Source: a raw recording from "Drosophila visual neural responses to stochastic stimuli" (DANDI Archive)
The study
The authors image neurons of the motion-detection circuit in the optic lobe of living fruit flies viewing visual stimuli. They alter ion channel expression in single cell types to ask how input timing sets the speed tuning of the direction-selective T4 (light edges) and T5 (dark edges) cells.

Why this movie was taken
It is one of many recordings across genotypes. Its label, T4T5_GC6f_Mi1, suggests a genetic control: a female carrying the Mi1 driver with no manipulation. T4 and T5 express GCaMP6f (brighter when calcium rises), imaged by two-photon at 930 nm. Left: fluorescence, fixed contrast. Right: dF/F against each pixel's 25th percentile in the clip, -39.9% (black) to +390.2% (white), dim pixels damped. The clip is raw frames 1-780 of 11199, four averaged per frame: 195 frames, about 0.31 s apart, 0-59.69 s at the stated 13 Hz (a 3 Hz header is taken as an error). Both panels have 1 px smoothing. Stored frames appear motion-corrected; bleaching is not corrected. The stimulus and its timing are not stored; stripes or uniform flicker are probably stray light. Scale is unrecorded; orientation may be rotated or mirrored. The excerpt was not chosen for its content and may be uneventful.

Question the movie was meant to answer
Does calcium in T4 and T5 change during the session in a control fly, and if so where, when and for how long?

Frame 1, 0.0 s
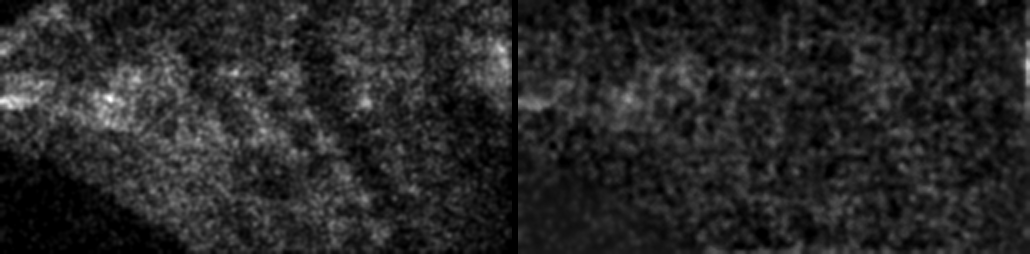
T4 and T5 are the fly's first strongly direction-selective motion neurons. From other work, T4 dendrites in the innermost medulla compare inputs from neighbouring points in space for light edges, and T5 dendrites in the lobula do so for dark edges (PMC6338461, PMC5582866). Both send axons to four lobula plate layers, each tuned to one direction. Mi1 is a fast, probably cholinergic input to T4 (PMC5435463) but not a major one to T5, so changing ion channels in Mi1 should alter the timing that T4 compares. This fly apparently carries only the driver, so it should show the unaltered circuit.

GCaMP6f marks a broad, grainy neuropil of fine T4/T5 processes, crossed by oblique dimmer bands and bordered by an unlabelled corner that is probably outside the labelled tissue. The bands could separate lobula plate layers, but orientation and depth are unknown, and T4 cannot be told from T5 here.

Most of the neuropil is near its low-calcium baseline, with dF/F little more than speckle. Calcium may be modestly raised in the bright processes on the side nearest that corner. A bright dF/F spot at the extreme opposite edge lies in the motion-correction margin and is not evidence of activity. One frame cannot separate a response from ongoing activity or photon noise, and brightness alone may reflect dense expression.

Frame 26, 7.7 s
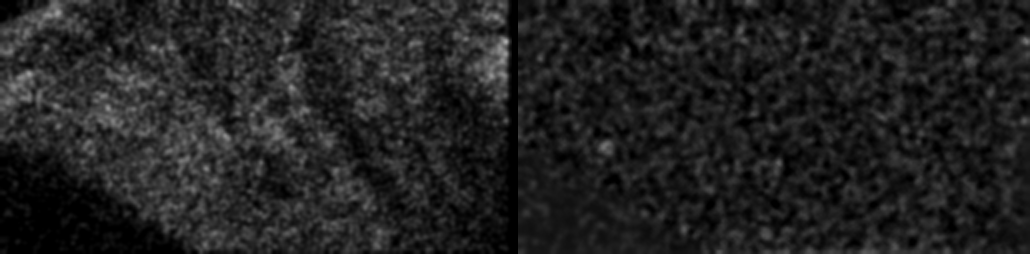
The T4/T5 processes near the unlabelled corner gain calcium briefly and then lose it, and the neuropil stays quiet afterwards. Their patchy dF/F elevation strengthens from 0.0 to 0.3 s, when it spreads over more of the neuropil on that side, then fades into speckle by about 1.2 s. It does not return up to 7.7 s. Rising before falling supports the tentative reading of a real calcium transient, because a response that was merely ending would only decay. GCaMP6f signals typically fall over a few hundred milliseconds, which fits the decline. The cause is unknown: the light leaking into the unlabelled corner does not change clearly then, although a start-up artefact or an earlier stimulus remains possible.

The opposite edge stays bright throughout the quiet period, so its brightness mostly reflects dense labelling or resting fluorescence, not sustained activity.

In other work, T4 and T5 respond weakly without preferred-direction motion, so the quiet probably means they lack effective drive. A small spot at 7.7 s, near the corner, could be one terminal's transient or noise; it needs to persist to count.

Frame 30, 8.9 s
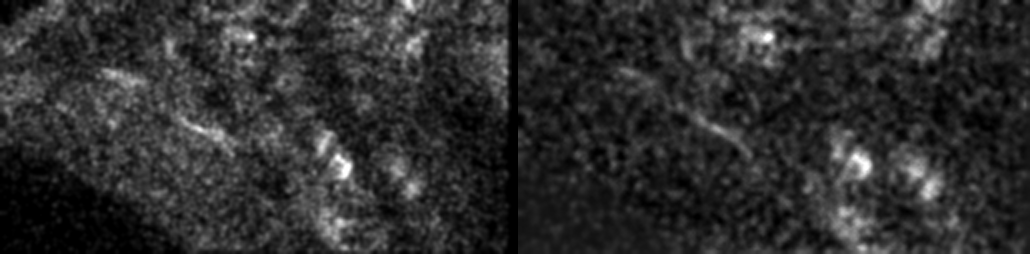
T4/T5 processes now switch on in discrete groups, the first clear calcium response of the clip. The neuropil is quiet at 8.0 s. A patch at the edge of the field farthest from the unlabelled corner brightens by 8.3 s, thin processes and clusters deeper in the field join by 8.6 s, and the clusters intensify sharply by 8.9 s. Most neuropil beside the corner stays near baseline, which argues against stray light or a global artefact.

The compact clusters are probably axon terminals or dendritic clumps, and the thin lines neurites linking neuropils; their raised dF/F suggests that calcium rises along them too. Because T4 and T5 map visual space, staggered patches would fit a moving or local stimulus reaching different columns in turn. Spontaneous activity is possible, and without stimulus timing neither direction nor edge polarity can be assigned.

The spot at 7.7 s did not persist, so it was probably noise.

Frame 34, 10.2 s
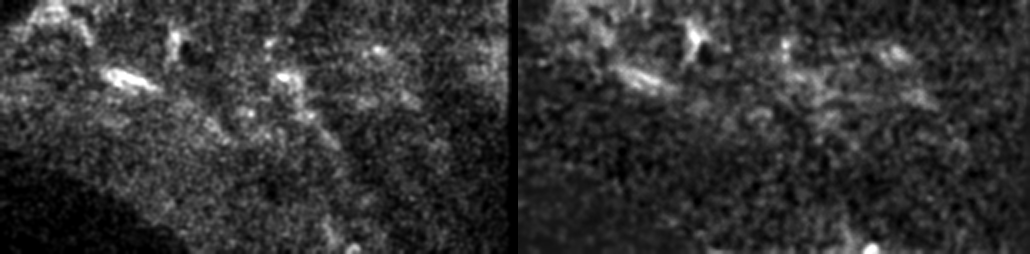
T4/T5 activity now moves across the neuropil as successive groups take turns. The two neighbouring clusters from 8.9 s give way to much stronger calcium in adjoining processes at 9.2 to 9.5 s. The larger group's active zone then shifts farther along and breaks into beads at 9.8 s; by 10.2 s the smaller group is nearly at baseline, while the larger one keeps about a third of its peak. An elongated process that began rising at 8.9 s peaks near 9.5 s and outlasts them, while a forked process, weak until 9.5 s, switches on sharply at 9.8 s and peaks at 10.2 s.

The elongated process and a spot at the field edge hold their places meanwhile, so tissue drift is unlikely. The clusters seen at 8.9 s were therefore the start of a travelling sequence. Light leaking into the unlabelled corner, where there are no labelled processes, begins to climb over the same second, so the fly's screen is probably brightening. A light edge sweeping across the screen would explain both, driving neighbouring columns briefly in turn; T4, which is tuned to light edges (PMC5582866), would then carry this response. GCaMP6f decay probably lengthens each transient, and paired clusters advancing together could be two retinotopic layers or neuropils.

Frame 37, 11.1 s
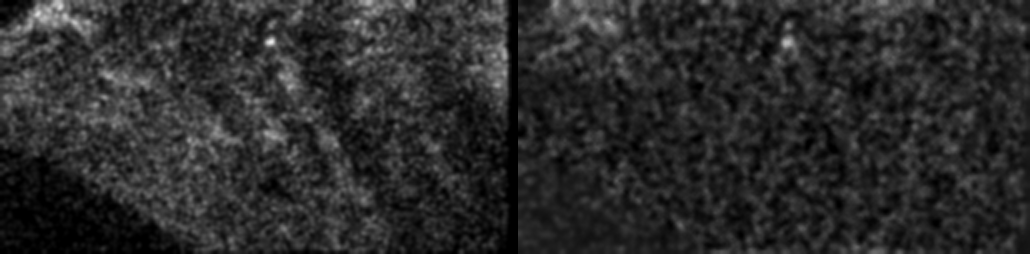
The T4/T5 response winds down, and by 11.1 s most of the neuropil is back at baseline, nearly 3 s after this bout of calcium activity began. The last groups still take turns: the forked process falls to under half its peak by 10.5 s and near baseline by 10.8 to 11.1 s, as a compact spot deeper in the field, already rising at 10.2 s, brightens sharply and a patch appears at the edge nearest it. Spot and patch stay high at 10.8 s; by 11.1 s the patch has faded, and a weaker remnant of the spot and a dwindling group at the edge nearer the corner remain. The elongated process declines gradually too, reaching near baseline after about 2 s of activity.

The spot is probably one terminal or a small bundle. Its late onset fits a moving edge reaching the last imaged columns. The light leaking into the unlabelled corner is still climbing, so the edge has probably passed these receptive fields while it goes on crossing the rest of the screen. The graded declines fit fading drive plus calcium clearance and indicator decay. One bout cannot fix the cause; repetition in the same order would favour a stimulus.

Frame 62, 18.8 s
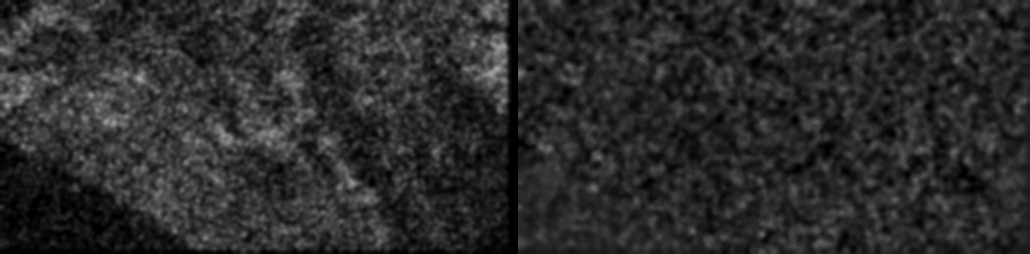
T4 and T5 return to rest and show no clear local calcium response from 12.3 to 18.8 s. The compact spot and a weak patch of processes at the field edge, both still slightly raised at 11.1 s, fade by about 11.7 s. The bout therefore lasted a little over 3 s. Later dF/F specks do not persist or grow beyond noise.

The resting fluorescence still outlines the same neuropil and dimmer bands, so a loss of focus does not explain the silence. Calcium entry has probably stopped and pumps have cleared the remainder.

The whole image nevertheless settles slightly brighter than before the bout. The lift is even and includes the unlabelled corner, climbing until about 13 to 14 s and then holding, so it is probably stray light from a brighter screen rather than lasting calcium. The first bout thus ran while the screen went from dark to bright, as expected if a light edge crossed it. T4 and T5 then stay quiet on a steadily bright screen, which fits their known need for motion: brightness alone does not hold them active. Whether the same groups fire again in the same order remains the useful test.

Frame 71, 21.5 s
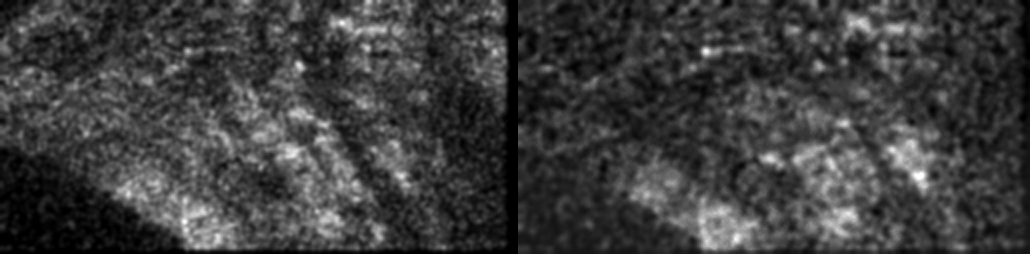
T4/T5 begin a second calcium bout, broader than the first. The neuropil is still quiet at 20.6 s; by 20.9 s calcium rises weakly in patches on both sides of a dimmer oblique band and at the field edge near the unlabelled corner. By 21.5 s these groups are strongly active, joined by two patches bordering the corner and fine processes on the opposite side of the field.

The band stays comparatively quiet between the active groups, which fits separate layers or neuropils sharing one drive, though their identities remain unknown. Onset comes about 12 to 13 s after the first. The stray light in the corner, steady since about 14 s, starts to fall just as this bout begins, so the screen is now probably darkening and a dark edge is the likely drive.

That would explain why different places lead. The corner border, silent in the first bout, now exceeds 100% dF/F, whereas the elongated process that was then strongest barely responds. From other work T5, not T4, signals dark edges (PMC5582866), so the border is probably rich in T5 processes, perhaps dendrites. A second direction of motion could also shift the active groups.

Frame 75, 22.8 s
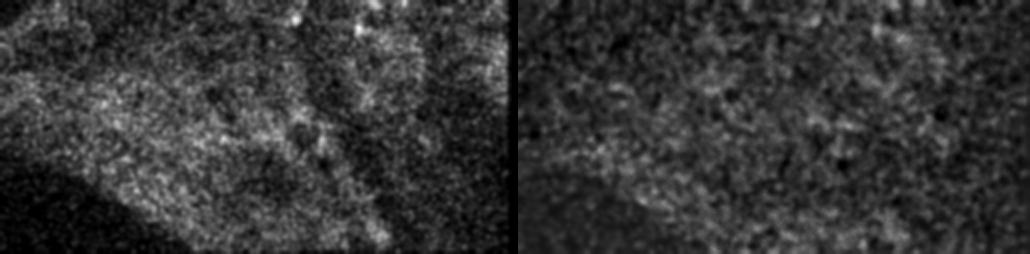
T4/T5 activity moves on through the neuropil and then fades, with broad calcium still weakly raised at 22.8 s, about 2 s into this second bout. The groups flanking the dimmer band fall first. Beside the unlabelled corner, the strongest calcium shifts between neighbouring patches along the border by 21.8 s, away from where it started, then spreads farther along it as a weaker strip at 22.2 s. A curved, thin process deeper in the field brightens at 22.2 s as most patches fade. A compact spot at the far edge peaks at 22.5 s. By 22.8 s the bright patches have gone, but a diffuse rise persists over much of the neuropil, including the corner border.

The sequential shift along the border strengthens the idea that columns are driven in turn by a moving edge. The stray light keeps falling, so that edge is probably dark and still crossing the screen. The flanking groups also light in the same sequence as in the first bout, so the two edges may have moved the same way across these columns. The curved process is probably a neurite and the spot a terminal or bundle. Graded fading fits drive leaving these columns while calcium is cleared.

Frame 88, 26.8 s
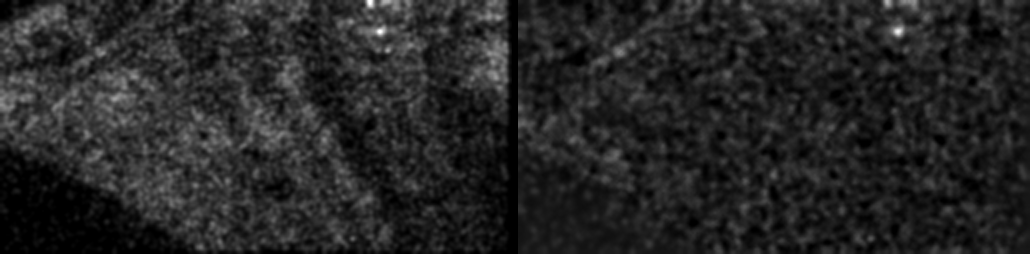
T4/T5 calcium now persists in a few thin processes and one compact group, while the broad response dies away by about 24 s. A short neurite-like segment is faintly raised at 23.4 s, and a kinked fibre stands out nearby at 24.0 s. A long, straight process across the neuropil from the unlabelled corner, faint at 24.0 s, strengthens by 24.6 s. It is joined by a parallel one, clear at 25.5 s, and is weak again by 26.8 s. As these processes fade, a cluster at the field edge beyond the dimmer band brightens from 25.5 s, leaving a compact spot strong at 26.8 s.

The long processes are probably axons or linking neurites, and the spot a terminal or small bundle. The stray light goes on falling until about 25.5 s, so these late sites are probably the tail of the same sweep, as a dark edge reaches the last imaged columns, rather than separate spontaneous activity. The response to this edge would then span about 6 s, with far fewer processes driven late. The fibres also emerge in raw fluorescence, which calcium alone could cause, although slow focus change could contribute; the spot's sharp local rise is stronger evidence for calcium entry.

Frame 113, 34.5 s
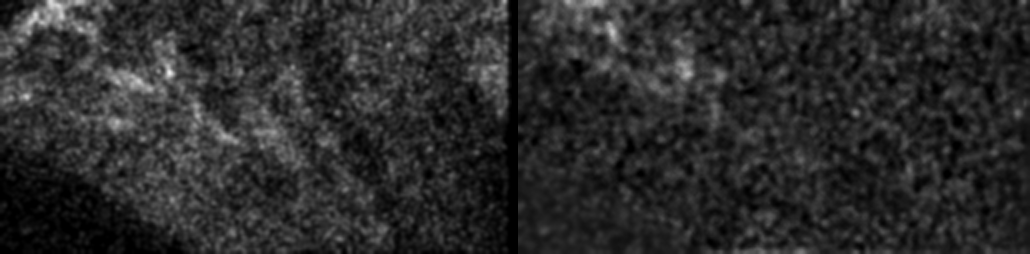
T4/T5 rest for about 4 to 5 s, then begin another calcium bout. The compact spot from 26.8 s has gone by 28.0 s, and no activity stands out from noise through 32.0 s, while the stray light stays low. From 32.3 s two separate groups at the field edge, one on each side of the dimmer band, begin to rise, and by 33.2 s they are strongly raised. By 34.5 s both are back near baseline, and a loose chain of processes is active instead, running from the edge nearer the unlabelled corner into the neuropil.

The two edge groups are the places that opened the first bout, so their neurons are probably being driven by the same kind of edge again. The stray light supports this: it begins to climb around 33 s, as it did then, so a light edge has probably started across a dark screen. The chain that follows had lit only late in the first bout, so the order beyond the opening groups differs, perhaps because the edge moves another way.

Onset comes about 11 s after the second bout began, close to the earlier interval, which strengthens the case for a timed stimulus.

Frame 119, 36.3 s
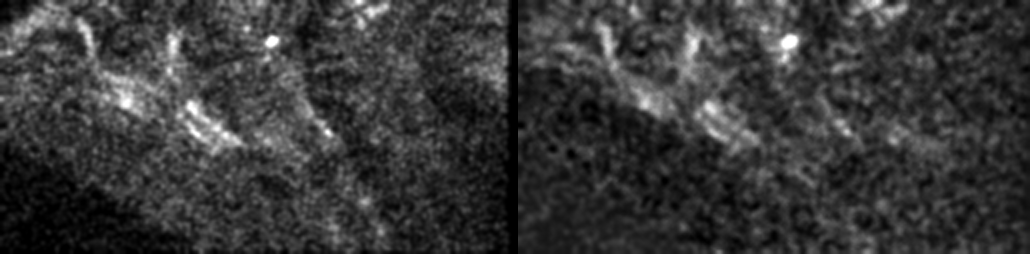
The third T4/T5 bout does not end after the handover at 34.5 s but builds into a second, wider wave that is still active at 36.3 s, about 4 s after onset. A thin straight process with one bead lights abruptly at 34.8 s and fades by 35.4 s, while calcium persists at the nearby field edge. From 35.7 s, part of that process and two elongated groups farther in rise together, strengthening at 36.0 s. By 36.3 s another thin process, a very strong compact spot and patches across the dimmer band have joined.

The groups resolve into parallel strands, probably bundled neurites or terminals of neighbouring columns. The stray light climbs steadily throughout, so one light edge still crossing the screen is a simpler explanation than a fresh stimulus. The compact spot, the last site to fire in the first bout, now lights before the clusters that led it, and the forked process is strong at the same time; an edge moving the opposite way over these columns would do that. Neuropil directly beside the unlabelled corner stays near baseline, so this is not a global artefact. The thin processes change shape between moments, but the groups' steadier rise favours calcium entry.

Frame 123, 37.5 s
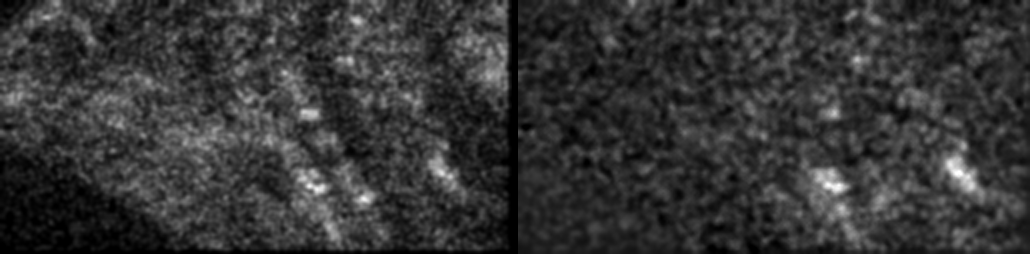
T4/T5 activity passes out of the groups that led the second wave and into others farther along the neuropil. The paired strands weaken at 36.6 s as calcium rises in a thin line continuing along the border of the quiet neuropil and in beads at the edge beyond. By 36.9 s, clusters between old and new groups and patches across the dimmer band have joined. The leading groups are almost at baseline by 37.2 s; by 37.5 s strong calcium remains in just two compact groups, on opposite sides of the band.

Both sides of the band shift broadly the same way, which supports parallel retinotopic layers or neuropils following one moving stimulus. Along these strips the order is roughly the first bout's in reverse: the spot and strands come before the clusters, and the part of the clusters that led then now comes last and more weakly. With the stray light still rising, a light edge moving the opposite way is the likeliest drive. The path is not a clean sweep: the edge beads rise and fade before the final group set back from them, so local branching or layers with different tuning may matter. The bout has now lasted about 5 s.

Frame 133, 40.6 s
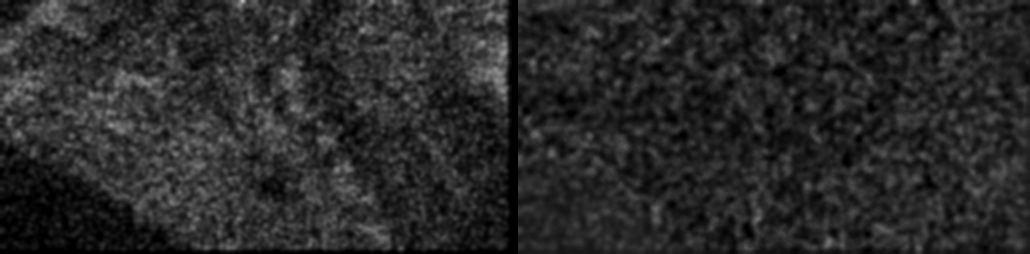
T4 and T5 end their third calcium bout and then rest. Of the two compact groups strongly active on opposite sides of the dimmer band at 37.5 s, one has faded by 37.8 s. The other dims while calcium passes on into processes farther along its strip, and by 38.2 s both sides are near baseline. Only noise-level dF/F specks appear after that through 40.6 s. The bout therefore lasted about 6 s.

The last handover follows the direction of the wave, so the edge probably leaves one layer's imaged columns slightly before the other's. The stray light in the unlabelled corner reaches its upper plateau at about 38 s, as the last group fades, and then holds. This suggests that the light edge has finished crossing and the screen is again steadily bright, and it explains why overall dF/F stays slightly above its level before the bout without any local activity. GCaMP6f decay is fast enough for these losses, and the resting neuropil and its bands remain recognisable.

If the bouts are timed by a stimulus, the earlier spacing of roughly 11 to 13 s predicts another at about 43 to 46 s, probably with a darkening screen.

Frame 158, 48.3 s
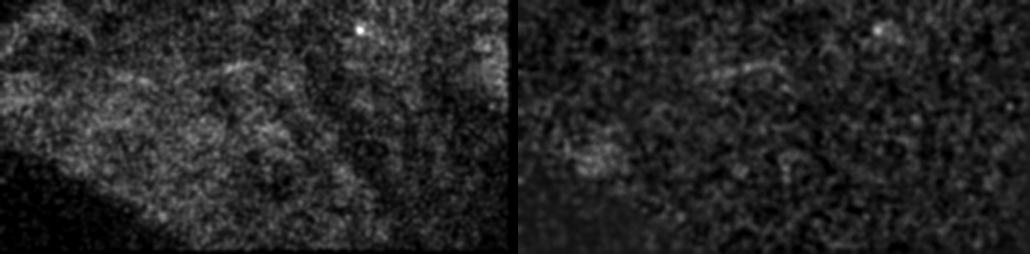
T4/T5 stay at rest through 44.3 s, then show a weak, brief flicker before three separate sites become active by 48.3 s. At about 45.5 to 46.2 s calcium is faintly raised along the straight process that lit late in the second bout and in a small group at the field edge beyond the dimmer band; both are gone by 47.1 s. By 48.3 s calcium is modestly up in a diffuse patch beside the unlabelled corner, in a thin curved process deeper in, and in a sharp spot near the far edge.

The flicker falls within the predicted window of 43 to 46 s, and the stray light starts to fall at about 45 s, so a dark edge has probably begun to cross the screen. The sites support this: the straight process, the corner border and the curved process were all active in the second bout, when the light was also falling. Their order is now reversed, since the border and curved process had fired then before the straight process. An edge moving the opposite way would do that, and the pause between would be the time it takes to reach the next imaged columns. The patch is probably many fine processes, the curve a neurite, and the spot one terminal or small bundle.

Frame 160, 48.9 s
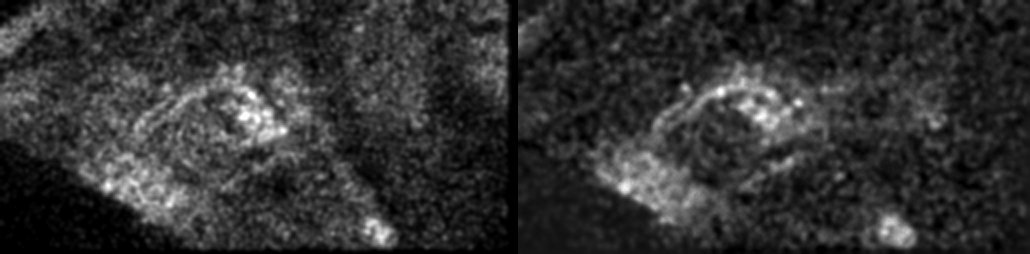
T4/T5 activity broadens into the main part of a fourth calcium bout. The patch beside the unlabelled corner and the curved neurite-like process strengthen together by 48.6 s, when a short straight process and a group at the field edge also switch on. By 48.9 s the patch has spread along the border, and a dense, beaded cluster is very strongly active where the curved process ends. The sharp spot near the far edge fades instead, so it did not join this wave.

The neuropil enclosed by the curve stays much nearer baseline, which argues against a global artefact. The beads are probably terminals or varicosities of neighbouring columns. The corner border and curved process fired together in the second bout too, but there the far stretch of the border led and this one followed; now this one leads. Border spread in the new direction fits a dark edge moving the opposite way, and the stray light is still falling, close to its lower level. Near-simultaneous onset at separate sites suggests several columns or layers share the drive. The elongated process that dominated the first bout stays weak, consistent with T5 rather than T4 carrying most of this response.

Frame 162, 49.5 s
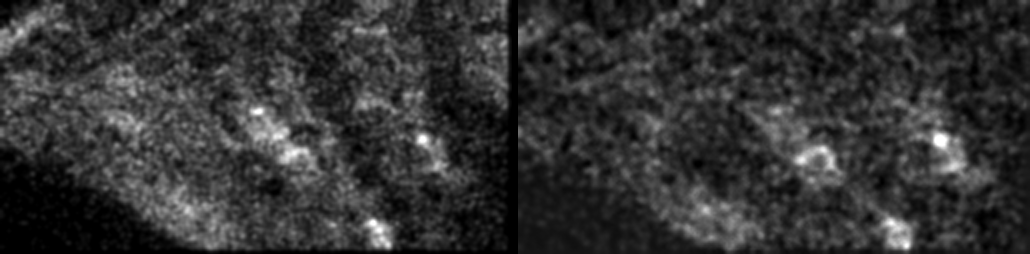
T4/T5 activity in this fourth bout now travels through three separate strips of neuropil in broadly the same direction. Beside the unlabelled corner, calcium peaks farther along the border at 49.2 s as the first patch fades, and by 49.5 s only a weak zone remains, farther on still. The curved process dims over the same interval and is lost by 49.5 s. The beaded cluster hands over to an adjoining group, where active processes surround a quieter centre. Across the dimmer band, a new group switches on abruptly at 49.2 s and its activity also shifts along by 49.5 s.

This shared direction is good evidence for parallel retinotopic layers or neuropils following one moving stimulus, each column driven for a fraction of a second. It is opposite to the shift seen along the same border in the second bout. The stray light is reaching its low level, so a dark edge moving the other way is probably completing its sweep, and a patterned spontaneous wave is now unlikely. The group at the field edge stays strongly active in place, so whole-tissue drift cannot explain the shifts; its neurons probably receive longer drive.

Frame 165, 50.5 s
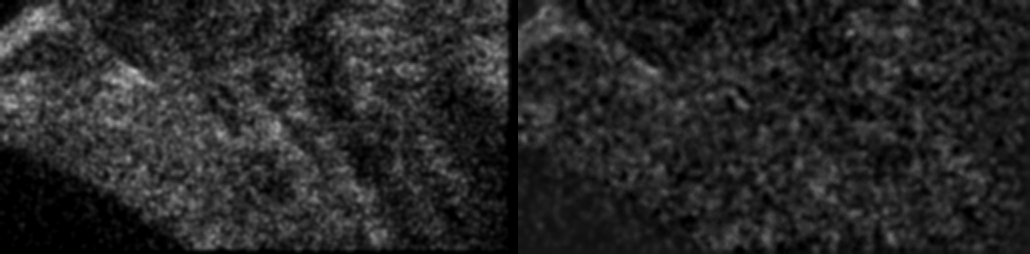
T4/T5 end their fourth calcium bout as all the active groups wind down together, about 2 s after the main wave began. By 49.8 s calcium has dropped in the strip beside the unlabelled corner, in the ring-like group and in the group at the field edge. The group across the dimmer band is the last to move on: its hottest spot fades while activity extends farther along. Only weak remnants remain at 50.2 s, and these sites are near baseline by 50.5 s.

The last handover again comes across the band, as at the end of the third bout, so the edge probably leaves that layer's columns last. The stray light has already settled at its low level by about 49.5 s, which suggests that the dark edge has finished crossing and the shared drive has stopped. Graded dimming over several tenths of a second fits calcium clearance plus GCaMP6f decay better than an abrupt focus jump.

A thin process near the densely labelled edge is faintly raised at 50.5 s. It could be a weakly active neurite or one shifting into focus, so it needs to persist or grow to count.

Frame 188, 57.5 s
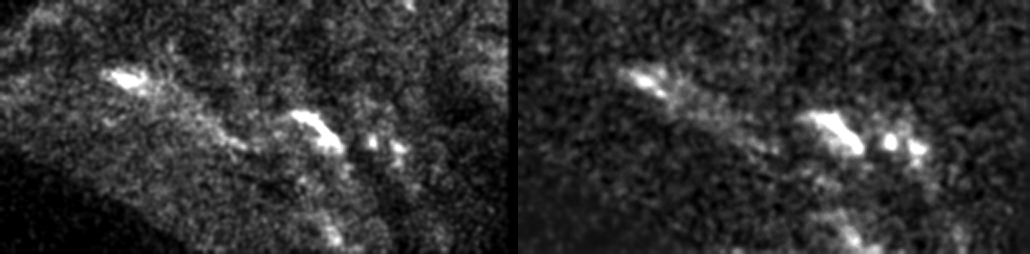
T4/T5 rest for about 6 s and then enter a fifth calcium bout, which starts at about 56.6 s in two groups at the far field edge. The thin process at 50.5 s is gone by 51.7 s, so it does not count as activity, and a pinpoint at 55.1 s is probably noise. By 57.5 s calcium is very high in an elongated group beside the dimmer band and in two compact spots near it. It is also raised in a group deeper in the neuropil with a weaker trailing process, and in a patch at the field edge.

This is the first bout over again: the same edge groups open it, then the same clusters, spots and elongated process light, in the same order, with each stage about 48.3 s after its counterpart. That passes the same-order test and makes spontaneous activity very unlikely. The light leaking into the corner is again low and only starting to climb, so a light edge is probably crossing in the first direction, driving mostly T4. With onsets near 8, 21, 32, 45 to 46 and 57 s, four edges about 12 s apart seem to form a cycle of about 48 s. Neuropil beside the corner stays near baseline, so the drive is selective.

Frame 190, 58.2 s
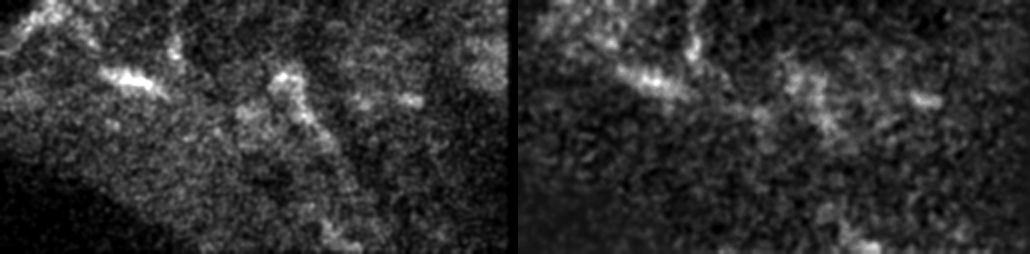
T4/T5 activity drains from the sites that led this fifth bout, while weaker calcium appears in neighbouring processes farther along the sweep. The elongated group beside the dimmer band shrinks to a hot core by 57.8 s and leaves only a faint remnant by 58.2 s; its two neighbouring spots fade as well. Diffuse patches rise beside them at 57.8 s, but most weaken again, leaving one compact spot. The group with the trailing process stays active longer, spreading slightly along its length before dimming, and the field-edge patch peaks at 57.8 s.

This staggered handover matches the first bout stage for stage, so the columns are probably driven in turn by the same moving light edge, with clearance and GCaMP6f decay shaping each fall. The short process strengthening through 58.2 s is the forked process that followed the same clusters at 9.8 s, so it is a recurring responder. The densely labelled edge rises at the equivalent moment too, which points to calcium rather than a change of focus. The response is somewhat weaker than the first time at several sites, perhaps from adaptation, bleaching or slight differences in the imaged plane.

